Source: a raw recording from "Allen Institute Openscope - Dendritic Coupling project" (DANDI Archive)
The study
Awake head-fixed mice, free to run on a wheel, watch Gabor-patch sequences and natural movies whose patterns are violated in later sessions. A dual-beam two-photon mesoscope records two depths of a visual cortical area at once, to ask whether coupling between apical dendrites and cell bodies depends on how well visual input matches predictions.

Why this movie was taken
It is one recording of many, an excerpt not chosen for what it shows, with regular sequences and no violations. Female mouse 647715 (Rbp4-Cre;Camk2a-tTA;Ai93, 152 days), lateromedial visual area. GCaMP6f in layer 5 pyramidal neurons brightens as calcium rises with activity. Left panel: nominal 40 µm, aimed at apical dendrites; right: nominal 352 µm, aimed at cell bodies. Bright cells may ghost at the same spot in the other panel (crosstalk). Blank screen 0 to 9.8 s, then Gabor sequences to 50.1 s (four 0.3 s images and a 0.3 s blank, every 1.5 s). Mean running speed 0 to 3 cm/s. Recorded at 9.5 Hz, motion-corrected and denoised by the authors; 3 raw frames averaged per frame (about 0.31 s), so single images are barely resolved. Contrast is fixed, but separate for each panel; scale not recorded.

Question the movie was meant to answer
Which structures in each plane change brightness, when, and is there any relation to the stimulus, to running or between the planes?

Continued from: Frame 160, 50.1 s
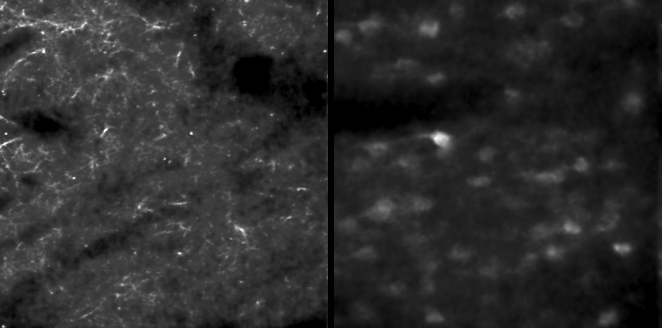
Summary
Layer 5 pyramidal neurons spike at deep somata and receive feedback on superficial tufts; GCaMP6f reports calcium entry in both. Over 50 s, single somata mostly fired in turn, each brightening within a frame or two and clearing over about a second or more. Activity was sparse before the Gabors: somata were decaying at 0 s, and others flared at 2.8, 5.7 and 6.9 s. As the Gabors began, diffuse signal rose in both planes and transients became more frequent. Later bursts included a pair near 22.4 s and a cluster neuron firing at 19.2, 29.0, 30.3 and 47.0 s. The vessel-side neuron was active repeatedly from about 12 s. Looser group firing appeared at 28.4 and 43.5 s.

Superficial dendrites made brief transients, and several sets recurred: a corner dendrite at 11.7, 26.2, 33.7 and 40.3 s, three segments by the upper vessel at 18.3 and 38.4 s, and a pair at 14.2 and 49.2 s. Many superficial patches directly over bright somata rose and faded with them, probably as crosstalk.

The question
Partly answered. The movie shows clearly which structures change and when. Stimulus: Gabor onset brought the steepest step of the clip in diffuse signal, about 18% deep and 7% superficial, also seen in this mouse the next day but not in two other mice. Afterwards averages showed no 1.5 s rhythm, and most cells kept no fixed phase. One superficial segment beside the small vessel is an exception: all eight of its rises came 1.0-1.4 s into a sequence, unlikely by chance (about 1 in 100 after allowing for the dendrites tested), though most of the 27 sequences brought none. Running: 2.5 s averages of 0-3 cm/s did not follow the fluorescence of either plane (r about -0.1), too narrow and coarse a test to exclude a relation. Between planes, a looped dendrite and a distant soma flared once, together (21.1 s). In the same field the next day all seven transients of that dendrite came with rises of that soma, while several somatic rises lacked the dendrite. They are probably one neuron. Another pair (41.9 s) coincided once; the other dendrites kept no steady partner.

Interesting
1. The recurring dendrites fired without a constant somatic partner. In visual cortex almost all tuft events also appear in the cell's own soma (PMC6974354), so unfilmed somata are likelier than isolated dendritic spikes. I am confident in the recurrence, less in the cause. Sparse labelling with volumetric tracing would test it.

2. The vessel-side neuron burst repeatedly while its touching neighbour often stayed quiet. It may have stronger intrinsic bursting or different input, or may follow behavioural state or late images. The separate timing is fairly certain, the explanation is not. Longer recordings aligned to stimulus, running and pupil size could separate these.

3. In the probable soma-dendrite pair, the dendrite lost over half its signal by 22.1 s, while the soma was still bright at 22.4 s. Thin processes may clear calcium faster, or weak spiking may light the soma without reaching the tuft, as reported for about 40% of somatic events (PMC6974354). My confidence is moderate, as clipping and denoising distort decays. Raw traces following matched, evoked spikes would test it.

